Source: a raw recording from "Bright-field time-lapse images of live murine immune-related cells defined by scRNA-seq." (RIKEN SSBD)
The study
The depositors filmed single live mouse cells in bright field, then isolated each with an automated cell picker and profiled it by single-cell RNA sequencing, which gave its type. One set covers three cell lines (T cell, leukemia, hematopoietic progenitor); the other covers primary peripheral blood mononuclear cells (CD4+ T, CD8+ T and B cells).

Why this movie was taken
It is one recording of many in the primary blood set, collected to pair live images with a sequencing-defined type. It shows one primary CD4+ T cell. There is no reporter: grey levels are optical contrast and depend on focus. Nikon Ti2-E inverted microscope, 20x objective, one focal plane; 30 frames, 1 min apart, 0 to 29 min. The field is a 32 x 32 µm crop, enlarged 4x (bicubic) to 0.08 µm per pixel, so fine detail is limited; contrast is fixed and no frames were dropped or averaged. The crop appears to be re-centred on the cell in each frame (inferred), so travel cannot be read. No treatment, stimulus or control is recorded; medium, temperature and substrate are unknown.

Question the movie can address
What, if anything, changes in the cell's outline, size, internal texture and optical contrast over 29 minutes?

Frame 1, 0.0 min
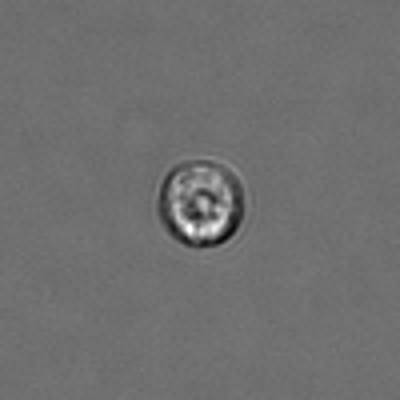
A circulating CD4+ T cell is built to wait and patrol: a nucleus of mostly condensed chromatin fills much of its volume, with a thin rim of cytoplasm holding a few mitochondria and small vesicles. In other work, cortical actin and ERM proteins, which tie that actin to the membrane, keep resting lymphocytes round and studded with short microvilli. Chemokine or integrin signals can break this symmetry within minutes, giving a leading edge and a trailing uropod, while antigen receptor engagement drives spreading and, over many hours, growth. No such stimulus is recorded here, so the movie asks what one isolated cell does on its own before it is picked for sequencing.

The cell now looks unpolarized and intact. Its outline is smooth and nearly circular, about 7 µm across, the size expected of a small, unactivated lymphocyte, and it shows no lamellipodium, uropod or bleb. The continuous refractive border suggests a sealed membrane around a rounded, weakly spread or unattached body. The mottled interior probably combines chromatin clumps with organelles packed around the nucleus, but the central ring-like feature cannot be assigned to a nucleolus or any other structure, because defocus in a nearly spherical cell can produce similar rings. One frame cannot establish viability.

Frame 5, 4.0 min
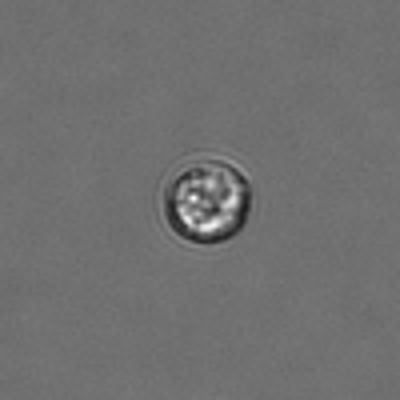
The T cell keeps its size and rounded, unpolarized state, but it is not stationary and its surface and interior are not static. Against the fixed background of the optics it is carried about 14 µm on a fairly steady heading, at 3–4 µm/min. With no front or rear, passive drift or rolling is likelier than crawling, and other cells of the set, a B cell included, are carried along similar headings.

The outline is irregular at about 1 min, with a shallow indentation on one flank, an angular corner and a flattened stretch between them. It is mostly smooth by 2 min, slightly uneven at 3 min and nearly circular now, still about 7 µm across. Uneven actomyosin tension in the cortex could produce this; a loosely held cell turning an uneven side into view is an alternative. From 1 to 3 min a pale, organelle-poor crescent also lies along one margin. It may be peripheral cytoplasm beside an off-centre nucleus, or tilt or uneven illumination.

The interior is rearranged in every frame, and the central ring is already gone at 1 min, which weakens any reading of it as a fixed structure. Whole-cell rotation is probably the main cause, with organelle movement, nuclear deformation and small focus shifts possibly contributing. The indentation alone does not show division or death.

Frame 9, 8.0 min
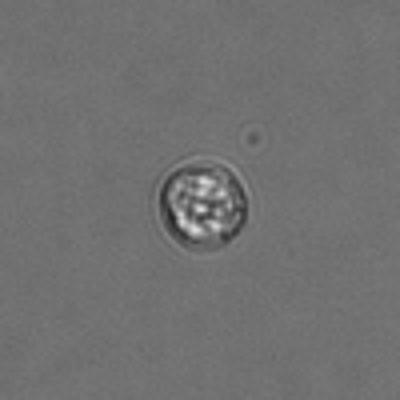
The T cell keeps deforming locally and then rounding up again, as it did around 1 min, which supports a soft cortex that yields and recovers rather than a one-off kink. At 5 min one flank is drawn into a blunt corner beside a flattened stretch. By 6 min only a shallow notch remains there, and the cell is nearly round now, still about 7 µm across. Fluctuating actomyosin tension or rotation could each explain this.

A thin, pale crescent lies along one margin at 7 min, on the side where one showed at 1–3 min, and along the opposite margin now. It may be cytoplasm or a shallow bulge cleared of organelles, but tilt or defocus could also make it, and the change of side argues against a leading edge.

A small particle, probably debris, appears to pass the cell. It stays still relative to the fixed background of the optics, so it is the cell that is moving, about 26 µm since 4 min and at 7–8 µm/min after 5 min. That is roughly one body diameter per minute without a front or uropod, which fits a rounded cell being carried or rolling better than crawling; stage drift could contribute. Rolling or tumbling would also explain the reshuffled interior.

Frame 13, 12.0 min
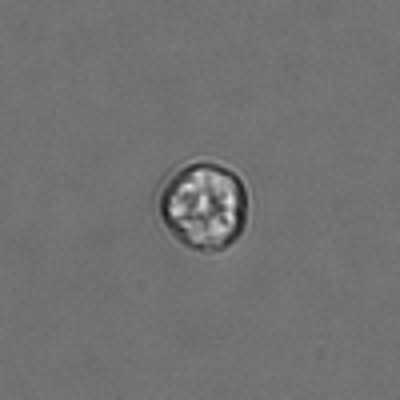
The T cell goes on deforming and recovering without committing to a polarity. At 9 min one flank is pinched into a notch beside a blunt bulge. The cell rounds up by 10 min, narrows toward one end at 11 min, and is now faintly angular with a corner on another flank, still about 7 µm across. Because the uneven site changes and no protrusion lasts, local actomyosin fluctuations, rotation or both fit better than a sustained leading edge.

The pale crescent seen at 8 min is gone by 9 min, and by 11 min a similarly pale margin is back on the opposite side, where one lay at 1–3 and 7 min. This weakens the leading-edge reading and favours turning, tilt or uneven illumination. The thicker dark border now may only reflect focus. The interior is again reshuffled each minute.

The particle now separates from the cell at only about 3–5 µm/min before leaving the field. Because it is fixed relative to the optics, this means the cell itself slowed between 8 and 11 min. It then speeds up to about 11 µm/min in the last minute, on much the same heading. Such fast, straight travel by an unpolarized cell fits passive drift or rolling better than crawling.

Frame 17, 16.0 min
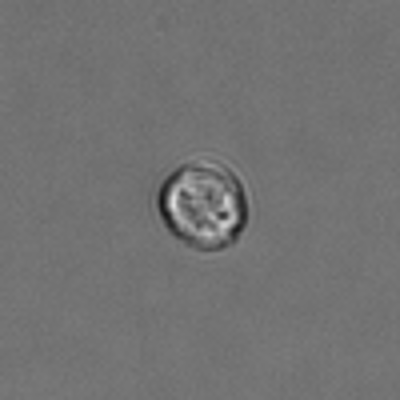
The T cell still keeps its size and does not polarize, but a clear, organelle-poor margin now recurs often enough to take seriously. A pale zone lies along one flank at 13 min, as the outline turns squarish. A faintly bordered bulge appears on the neighbouring shoulder at 14 min, a pale strip lies back toward the first flank at 15 min, and a crescent outside a second, inner dark contour is present now. All fall within roughly the same half of the cell, unlike the opposite margin at 8 min.

This preference need not belong to the cell. Its border has been faintest on much the same side in 14 of 17 frames, however the interior was turned, and a B cell from the set also averages its faintest border there, so uneven illumination probably contributes. Low bulges of peripheral cytoplasm, or an off-centre nucleus seen as the cell rocks, could still add to it. The cell stays about 7 µm across, so it is neither spreading nor swelling. A compact dark spot near one flank could be a granule or chromatin clump, but the reshuffled interior prevents tracking it.

Meanwhile the cell is carried another 29 µm on its earlier heading, slowing from about 10 to 5 µm/min.

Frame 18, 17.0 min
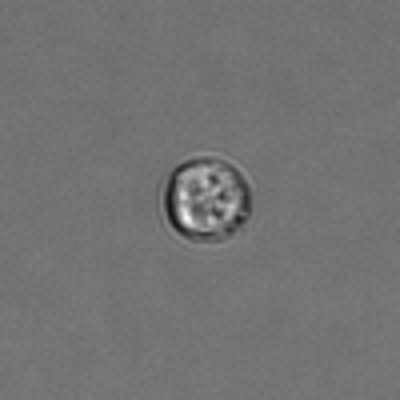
The T cell rounds up again within a minute, from a slightly elongated, kinked outline to a nearly circular one about 7 µm across. This is the same yield-and-recover behaviour as before, with no sustained polarity. The pale crescent outside an inner dark contour is gone from the shoulder where it lay at 16 min, and a thinner, fainter pale margin now lies roughly opposite. Uneven illumination cannot by itself explain a pale margin there, so rocking or rolling of a cell with an off-centre nucleus, or a focus shift, probably contributes as well; one weak cortical patch bulging repeatedly fits less well.

Next to that margin, close to where the outline was kinked at 16 min, the border is broken by two small dark bodies. They could be a membrane fold or ruffle, or granules or mitochondria pressed against the cortex. With no swelling and no loss of the refractive border elsewhere, this does not suggest rupture. Several dark clumps now stand out inside, but none can be matched to the spot seen at 16 min.

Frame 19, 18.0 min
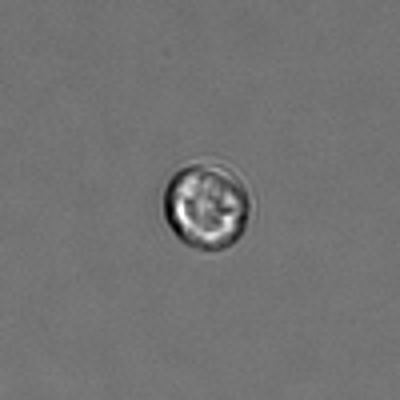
The T cell keeps its membrane border and its size of about 7 µm while its periphery reorganizes again within a minute. The two dark bodies at the margin are gone and the border there is continuous, which argues against rupture or lasting damage and fits a transient fold, or organelles that moved or turned out of focus.

A narrow pale crescent, outside an inner dark contour, now lies on nearly the opposite side from the faint margin at 17 min. It is back where the border has been faintest in most frames, so illumination may favour that side, but the doubled contour now is unusually distinct. A rocking cell with an off-centre nucleus or a low cytoplasmic bulge that comes and goes remains possible. Neither margin has become a lasting leading edge.

Inside, a bright arc now partly encloses a greyer, mottled region. That region may be the nucleus, with clearer cytoplasm around it, but light refracted by a rounded cell could produce the same arc. The separate dark clumps have given way to a wedge near one flank and cannot be matched individually, so this is not evidence of chromatin condensation.

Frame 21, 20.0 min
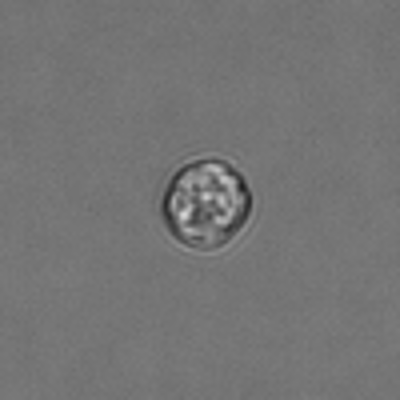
The T cell again disturbs one part of its surface and restores it within about a minute, without polarizing. At 19 min the shoulder that carried the pale crescent at 18 min has a faint, uneven border with a small bright bump. Because the site is the same, a low bulge or ruffle of thin cytoplasm, pushed out and then drawn back by the cortex, becomes somewhat more plausible, though rocking could also show it. By now the border there is closed and dark again, with only a shallow notch on that flank, so the gap was not rupture.

A pale, organelle-poor zone containing one dark streak now lies at roughly the opposite margin, which still fits turning of an asymmetric cell. The bright arc was already gone at 19 min, replaced by even mottling, so my reading of the greyer region as the nucleus is weakened. The softer border and slightly larger outline, still about 7 µm, are within focus variation and do not establish swelling.

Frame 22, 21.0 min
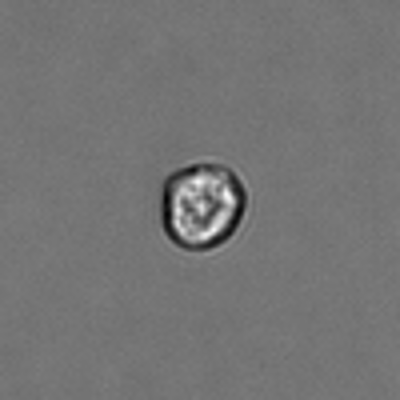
The T cell deforms again, swapping its rounded outline for an angular one within a minute while staying closed and unpolarized. One shoulder is drawn into a blunt corner between two flattened stretches, and a second, softer corner lies on the opposite flank, near where the shallow notch was at 20 min. Two corners at once suggest uneven cortical tension around the cell rather than a single leading edge, but a rolling, slightly irregular cell could present the same profile.

The cell's optical contrast also jumps: the border becomes about 60% darker than at 20 min, darker than at any time before, and the rim inside it brightens. A neighbour filmed on the same plate changes contrast abruptly at the same minute, so a focus step is the likely cause, not condensation or death. The pale zone with its dark streak is gone, and a continuous dark border now closes that margin. Because focus has changed, its loss cannot be read as a protrusion being withdrawn.

Inside, a bright band lines one side of a dark, V-shaped feature, which could be nuclear or organelle material but cannot be matched to earlier clumps. The outline is slightly smaller, near 7 µm, which focus explains better than shrinkage.

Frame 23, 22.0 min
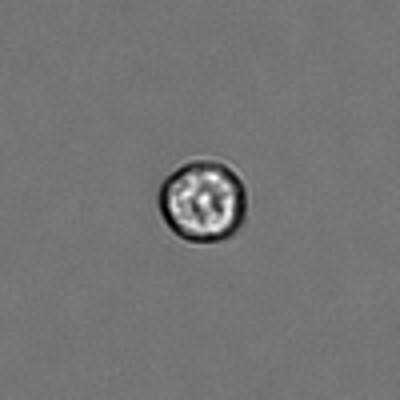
The T cell smooths its outline within a minute, losing both the blunt corner and the softer opposite one and leaving only faint flattening along a few stretches. It does not become rounder overall: it is now a mild oval, about 7.4 by 6.7 µm, at least as elongated as at 21 min. The border is about as thick and dark as at 21 min, so a focus shift is a poor explanation for this change. Corners formed by uneven actomyosin tension, then smoothed as the cortex evens out, would fit, but an irregular cell turning a smoother profile into view would look the same.

No pale, organelle-poor margin shows for a second frame, though the focus reached at 21 min may simply hide it. Inside, a brighter central spot sits between two dark patches, loosely resembling the V-shaped feature and its small bright centre at 21 min. Part of that nuclear or organelle material may have persisted, but a rounded cell also focuses light centrally, so the spot cannot be called a nucleolus. Nothing here indicates swelling, spreading or blebbing.

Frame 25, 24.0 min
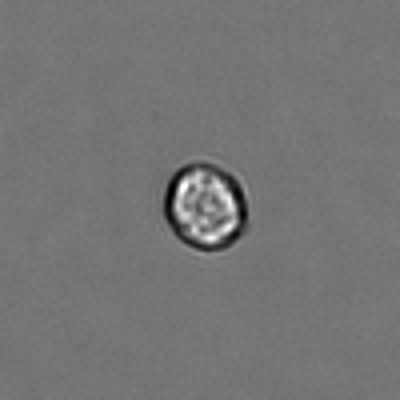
The T cell moves from a mild oval to a slightly stronger egg shape over two minutes, without forming a leading edge or uropod. One shoulder is already flattened at 23 min. By now the same side carries a long flat stretch with a shallow dent, and the cell tapers toward the adjoining end, about 14% longer than wide against 9–10% at 22 min. Over the same two minutes its long axis turns steadily, by about 20° per minute. Gradual turning of an already oval cell therefore accounts for much of the change, although a local rise in cortical actomyosin tension could add the dent and the extra elongation. A faint grey smudge hugs the outside of one flank at 23 min and now; it may be a small fold or out-of-focus material. The border stays closed and the cell remains about 7 µm across, so this is not swelling or spreading.

Inside, the central bright spot dims within a greyish ring at 23 min, and now only finer mottling remains, surrounded by a brighter rim. The greyer centre may be the nucleus, but the spot's fading makes a fixed nucleolus less likely than focused light or material turning out of view.

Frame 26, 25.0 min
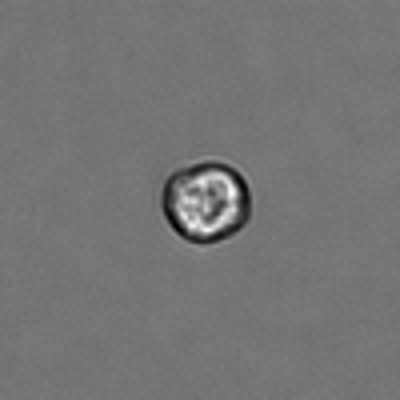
The T cell drops its egg shape within a minute, so the one-sided change over 22–24 min does not build into polarity. The flank that was flat and dented is now rounded. A sharper notch lies across the adjoining end, setting off a low, blunt shoulder, and a soft corner beside a flattened stretch sits roughly opposite. The long axis has swung by about 55°, much faster than the steady turning before, while the cell stays about 7 µm across, so its shape changed without evident swelling or spreading.

If the two dents are the same, the cell may have turned in the plane, carrying dent and axis together. The interior does not clearly turn with them, so tumbling, or actomyosin tension relaxing on one side and rising on another, remains possible.

Inside, the fine mottling has given way to a dark hook beside a bright arc, recalling the V-shaped feature at 21 min. Nuclear or organelle material may be returning to view, but its identity is uncertain. The continuous border argues against rupture, and the low shoulder is not yet a bleb or leading edge.

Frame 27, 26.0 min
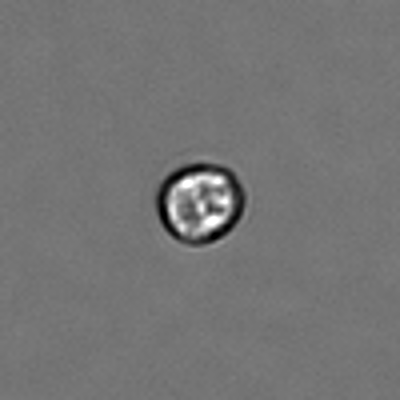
The T cell smooths out the notch and low shoulder within a minute, so that shoulder did not grow into a bleb or leading edge. The margin there is now evenly curved, while a shallower dent and blunt corner have appeared about a quarter-turn around the outline. The dent could have been carried there by in-plane turning, but the flattened stretch on the flank opposite the old notch stays roughly in place, which weakens the whole-body turn I suggested at 25 min. In this minute the cell is carried less than 1 µm, its smallest step so far, yet outline and interior change about as much as in faster minutes. Rolling along the surface is therefore not needed; local relaxation and renewed tension in the actomyosin cortex, or free tumbling in place, could do it.

Inside, the dark hook has broken into separate patches around a short bright central streak, with a broader grey area beside it, possibly nucleus. The streak recalls the central spot at 22 min. Because the border is also darker and the inner rim brighter, focus may contribute, so this does not show chromatin condensing.

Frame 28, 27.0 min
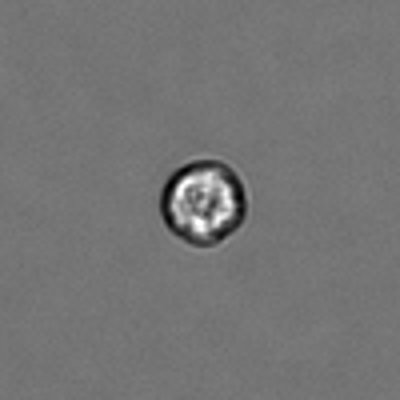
The T cell evens out one side and deforms on another within a minute. The blunt corner and dent of 26 min have rounded off, while a low bulge about 3 µm wide now protrudes at one end of the previously flattened flank, between two shallow dents. The border over it is thinner and greyer, and a bright, clear patch lies just inside. Cytoplasm pressed outward where the cortex is locally weaker, with tighter cortex on either side, would produce this, as in a small bleb or the start of one. A rolling cell presenting an uneven surface remains possible, and one frame cannot show whether the bulge will grow or retract. The rest of the outline is nearly circular and still about 7 µm across, so the cell is not clearly swelling or polarizing.

Inside, the central streak and separate patches have given way to finer dark mottling ringed by brighter material, much as at 24 min. This may be the nucleus with cytoplasm around it, but refraction in a rounded cell could look similar.

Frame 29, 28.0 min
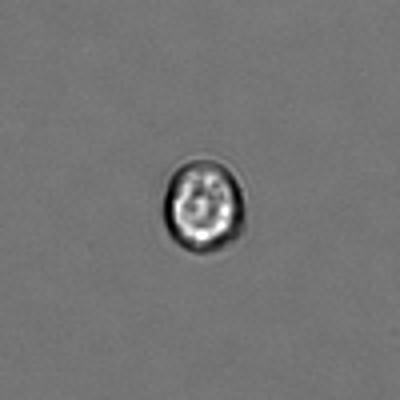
The T cell elongates within a minute, and the low bulge of 27 min no longer stands out as a separate bleb. The cell is now about 10–15% longer than wide, roughly 7.6 by 6.7 µm, with its long axis running close to the end that carried the bulge. Because it narrowed slightly as it lengthened, its projected area rose only about 4–5%, part of it the knob described below, which fits reshaping rather than swelling. Cortical tension squeezing the flanks could push cytoplasm toward both ends and merge the bulge into a broader curve, but a tumbling, slightly oval cell could show the same profile.

A small, grey, soft-edged knob now projects from the flank beside that end, next to a shallow dent. It may be a new small bleb, ruffle or membrane fold, though out-of-focus or adhering material is possible; a fainter grey smudge hugged the same flank at 23–24 min. It does not establish a uropod.

Inside, a curved bright spot among dark patches replaces the finer mottling, so the suggested central nucleus remains unconfirmed.

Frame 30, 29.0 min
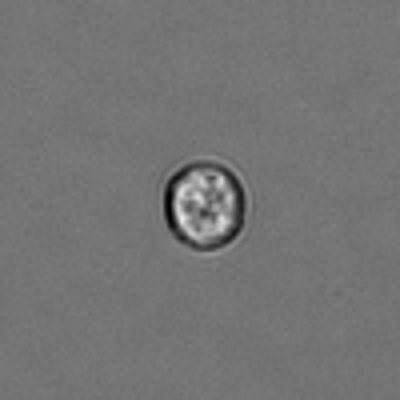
The T cell loses the small knob within a minute and partly relaxes its elongation, so neither becomes a growing bleb nor a uropod. A closed border with only a soft corner now runs where the knob projected. The cell is still slightly oval, about 7.3 by 6.7 µm, with a flattened shoulder and a faint dent on the opposite flank. Retraction of a small bleb or ruffle as the actomyosin cortex recovers would fit, but so would a fold turning out of view or loose material leaving.

The bright patches under the border have dimmed and dark clumps are scattered through the interior. The border is also thinner, so focus may contribute; this is not evidence of chromatin condensing.

Over 29 minutes the cell stays near 7 µm, closed and unpolarized while its outline keeps yielding and recovering. Against the optics it is carried about 170 µm along a nearly straight path, never turning back, which fits a loosely held cell drifting rather than crawling. That fits a small lymphocyte that has not spread or grown, but cannot separate cortical activity from tumbling or prove quiescence.

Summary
A small CD4+ T cell holds a large nucleus and little cytoplasm inside a thin actomyosin cortex. In other work, active ERM proteins keep resting leukocytes symmetrical until chemoattractants break that symmetry [PMC7073024]. Here the cell stayed about 7 µm across and formed no lasting leading edge or uropod, but its outline kept yielding and recovering. It was nearly round at 0 min, kinked at 1, 5 and 9 min, and smoother between. Pale, organelle-poor margins came and went from 1 to 20 min, mostly on one side. The cell became angular at 21 min, a smooth oval at 22, egg-shaped by 24 and notched at 25. A low bulge at 27 min gave way to an elongated profile with a small knob at 28; by 29 min the knob was gone and the cell was slightly oval. All the while it was carried about 170 µm relative to the optics, almost straight, at about 6 µm/min. Uneven cortical tension could drive the shape changes, but tumbling of an irregular, loosely held cell would look similar, and both may contribute.

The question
The movie answers partly. The outline clearly changes: compare 0 min (nearly round), 21 min (two corners), 25 min (notch and shoulder) and 29 min (slightly oval). Size shows no sustained trend; the small differences lie within shape and focus effects, and cell height, hence volume, is unmeasured. Internal texture changes in nearly every frame: frames a minute apart are about as unlike as frames ten minutes apart, so structures cannot be tracked or named. Contrast shows one lasting change: at 21 min the border darkens by about 60% within a minute and stays darker to the end. A neighbour on the same plate changes at the same minute, so this is probably a focus step, not a change in the cell. The movie cannot establish cause, activation state or viability.

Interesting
1. The cell travels straight without polarity. The fixed background pattern of the optics, with a speck that moves with it, reveals the path. Other cells of the set, a B cell included, follow similar headings, so passive drift is likelier than crawling, with moderate confidence; stage movement is not excluded. Filming fixed cells or beads in the same dish would test this.

2. The cell deforms at shifting sites, often recovering within a minute. The shape change is certain, the cause is not. Between 25 and 26 min it moved less than 1 µm yet outline and interior changed as usual, so rolling along the surface is not required; tumbling in place is not excluded. Fast 3D imaging of labelled actin and membrane, with and without a myosin or ROCK inhibitor, could separate cortical activity from tumbling.

3. Pale peripheral margins recur between 1 and 20 min, then are not seen as distinct crescents once focus has shifted. The border is usually faintest on one side, in a B cell too, so uneven illumination probably contributes, alongside an off-centre nucleus in a rocking cell. Nuclear and membrane dyes in z-stacks would test this.

4. The bulge at 27 min and knob at 28 each last about one frame. Blebs in other cells expand over 10–30 s and retract in 1–2 min [PMC4632591], so small blebs are possible, with low confidence; a fainter smudge at the knob's flank at 23–24 min makes a fold or adhering material plausible. Second-scale membrane and actin imaging would show bleb growth, and annexin V with a viability dye would check for early death.

